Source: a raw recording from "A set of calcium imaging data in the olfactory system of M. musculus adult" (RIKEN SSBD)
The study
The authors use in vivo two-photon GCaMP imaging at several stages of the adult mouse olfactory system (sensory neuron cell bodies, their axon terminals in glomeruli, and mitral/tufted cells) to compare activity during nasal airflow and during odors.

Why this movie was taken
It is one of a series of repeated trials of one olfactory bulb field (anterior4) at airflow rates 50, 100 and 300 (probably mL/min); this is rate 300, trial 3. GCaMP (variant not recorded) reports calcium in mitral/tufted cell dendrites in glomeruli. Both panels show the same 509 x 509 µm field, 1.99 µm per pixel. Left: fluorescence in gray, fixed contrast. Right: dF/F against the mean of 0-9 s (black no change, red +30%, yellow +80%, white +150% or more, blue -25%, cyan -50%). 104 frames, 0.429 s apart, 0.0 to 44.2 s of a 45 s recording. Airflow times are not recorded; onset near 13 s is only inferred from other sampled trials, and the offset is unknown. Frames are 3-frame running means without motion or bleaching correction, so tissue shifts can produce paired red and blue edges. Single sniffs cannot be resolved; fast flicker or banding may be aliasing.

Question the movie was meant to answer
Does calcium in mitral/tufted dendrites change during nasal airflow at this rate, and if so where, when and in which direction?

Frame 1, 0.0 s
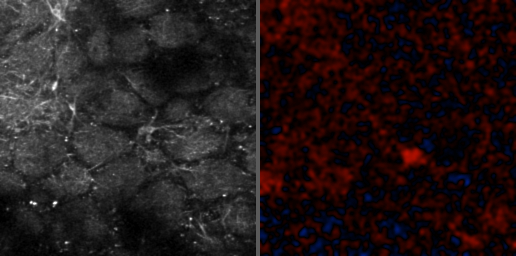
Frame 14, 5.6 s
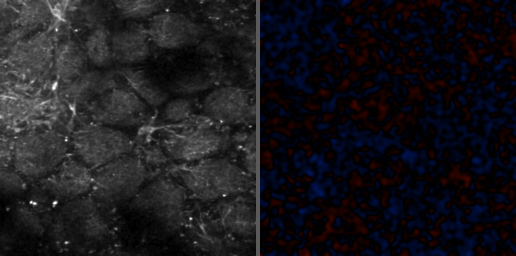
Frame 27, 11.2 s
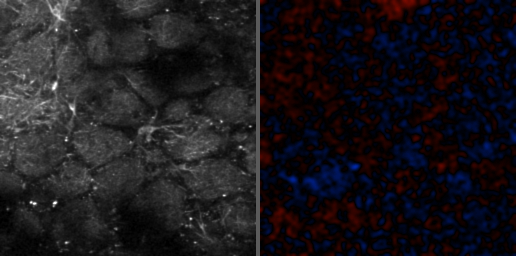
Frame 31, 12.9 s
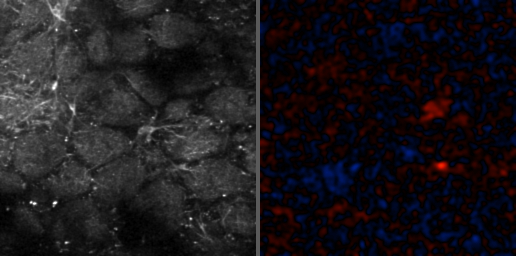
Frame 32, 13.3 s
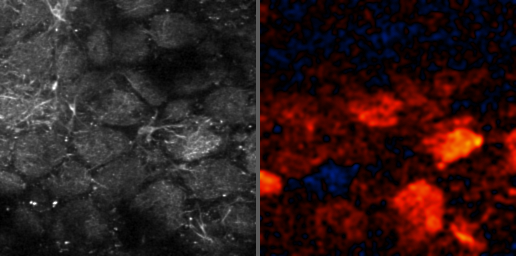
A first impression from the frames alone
Glomeruli active without airflow are largely those that airflow suppresses or barely drives. The contact sheets suggest a division of labour that the notes treat piecemeal. The upper-edge glomerulus is active at about 11 s, drops below its mean at about 16-20 s while neighbours are excited, and is active again from about 31 s. The small round glomeruli, the broad lower-right one and the lower-left one follow a similar course: spontaneous bursts, weak or brief excitation, a dip, then renewed activity. The strongest airflow responders show little visible bursting before or after. One possible cause is two glomerular classes, one with ongoing sensory or external tufted drive that can be interrupted, the other quiet but mechanosensitive. Another is that airflow changes which glomeruli are allowed to burst. The overlap comes from one trial. The notes already report that the lower-left glomerulus is not reliably suppressed in other trials, so the rule may hold only in part.

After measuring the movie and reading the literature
Restless glomeruli are often those airflow quiets
In one patch of a mouse's smell centre, 7 of 11 regions that flickered on their own without airflow fell below their resting level during the strongest airflow, and none of the 20 regions that this airflow kept strongly active had flickered beforehand.

The test that would decide the mechanism, sensory-terminal imaging of the same glomeruli, could not be run, and the test for two true classes came out weak. What remains is an observation in one field, presumably one animal.

That observation is real. In the main movie the named glomeruli rise 8-17% before airflow, fall 9-29% below baseline at 17-24 s, and mostly become active again; five strongly driven ones never rise more than 6% beforehand yet jump two- to nearly four-fold above baseline at onset. In 60 regions drawn from brightness alone, 11 are restless: 7 average below baseline in strong flow (5 in all four trials), 4 do not, and none is among the 20 strongly driven regions. Restlessness measured in other trials predicts the sustained response in all four rate-300 trials (tiles, rho about -0.43; regions, about -0.5). Real flicker added to driven glomeruli is readily detected, so they are truly quiet.

The raw-data averaging is unlikely to have produced this: longer lags than the running mean and a guessed detector offset leave the correlation between -0.40 and -0.58. Light scattered from bright neighbours is a better worry. Subtracting surrounding light weakens the correlation to about -0.35 and removes significance from the count test, so the clean split may be exaggerated.

The proposed reading must be narrowed. A glomerulus needs ongoing activity before airflow can visibly remove it, so part of the overlap is expected. With net-suppressed regions removed, the relation is no longer significant (rho -0.22, p=0.13; -0.01 after subtraction). In tiles a hint survives (p=0.037 and 0.062). Six of 13 below-baseline regions are not restless. Nor are all restless glomeruli barely driven: the small round one and a dark patch at least double at onset before falling. At rates 50 and 100 the late decrease is nearly field-wide and not selective, although restless tiles fall further, and onset excitation still anticorrelates with restlessness. Airflow level follows prior baseline only weakly, as a floor would predict, but that test is underpowered.

The source paper could not be read. The nearest paper opened, PMC6597857, already reports clean-air suppression whose detection depends on baseline; a stable uneven basal map (PMC13116878) and suppression growing with excitation elsewhere (PMC11908152) are also in print. What is left is the region-by-region comparison with signed response to strong odourless flow, a new case of a known kind. Inhibition, lost input and cell type remain untested as causes.

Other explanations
1. Two intrinsic classes (tonically active and weakly mechanosensitive against quiet and mechanosensitive). For: 0 of 149 driven tiles and 0 of 20 driven regions restless; among non-suppressed tiles rho -0.21, permutation p=0.037. Against: restless share in moderately excited versus driven tiles (15/189 against 0/149) gives permutation p=0.062; in regions 4/27 against 0/20, Fisher p=0.13, and after ring subtraction 1/32 against 0/11, p=1.0. Results vary with setting: with a guessed offset of 0.02 the region test gives p=0.007 unsubtracted and 0.25 subtracted; lag 5 gives p=1.0. Small round and dark patch are both restless and strongly excited at onset. About 12%.

2. Airflow changes which glomeruli may burst (state switch). For: rebound after offset. Against: the restless set before airflow already predicts the decrease across trials. The direct test, burst variance within the airflow window, failed as a measurement (14 frames). About 8%.

3. Processing or optical artefact. Brightness, drift, shot noise and detection limit are disfavoured; lags 3, 4, 5 and a guessed detector offset of 0.02 keep rho between -0.40 and -0.58, so the running mean does not make it. Scattered light from driven neighbours is only partly excluded: it adds positive signal, and ring subtraction weakens every test. About 15% that it exaggerates the clean split.

4. Depth or cell type: not tested. One driven glomerulus as dim as the dim restless ones is quiet.

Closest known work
NEAREST: PMC6597857 (opened, passages). Clean-air inhalation can suppress mitral/tufted cells (21/231 superficial tufted, 2/89 mitral), and detecting suppression depended on baseline activity. Same: clean-air suppression, dependence on ongoing activity. Differs: single cells and inhalation. Left as new: a region-by-region comparison of spontaneous variance with signed response to strong odourless flow across repeated trials of one field.

PMC13116878 (opened, passages): stable glomerulus-specific basal calcium map in awake mice, partly airflow-driven; says basal activity permits graded decreases. Differs: tonic ratio, not compared with signed airflow response in the passages read.

PMC3027679 (opened, passages): rat units with nasal airflow off and on; air-sensitive cells were silent (75%) or unsynchronised (25%) with flow off. Differs: units, rhythmic flow.

PMC11908152 (opened, passages): more excitation goes with more suppression in other mitral/tufted glomeruli; model mentions suppression of spontaneously active ORN input. Differs: odours, no measured link to spontaneous variance.

Connelly et al. 2015 and Iwata et al. 2017: seen only as references, not opened.

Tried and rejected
- Hand ROIs: circular, so replaced by tiles and brightness-only regions.
- Graded relation within excited regions: none (rho -0.12).
- Selective late decrease at rates 50 and 100: not found in tiles; regions significant only at 50 after ring subtraction.
- Anti-allocation with suppressed regions removed: not significant at the main settings, varies with offset and lag.
- One common burst source: mean pairwise correlation 0.17, up to 0.59 between two parts of the broad lower-right glomerulus and 0.50 between small round and dark patch.
- Burst variance within airflow: detrending made the covariance negative almost everywhere; uninformative.
- Post-airflow variance as predictor: rho -0.33 to -0.44 at 300 (-0.21 to -0.27 after ring subtraction), about zero at 50 and 100.
- Sensory-terminal comparison: needed, not possible in the movies available here.

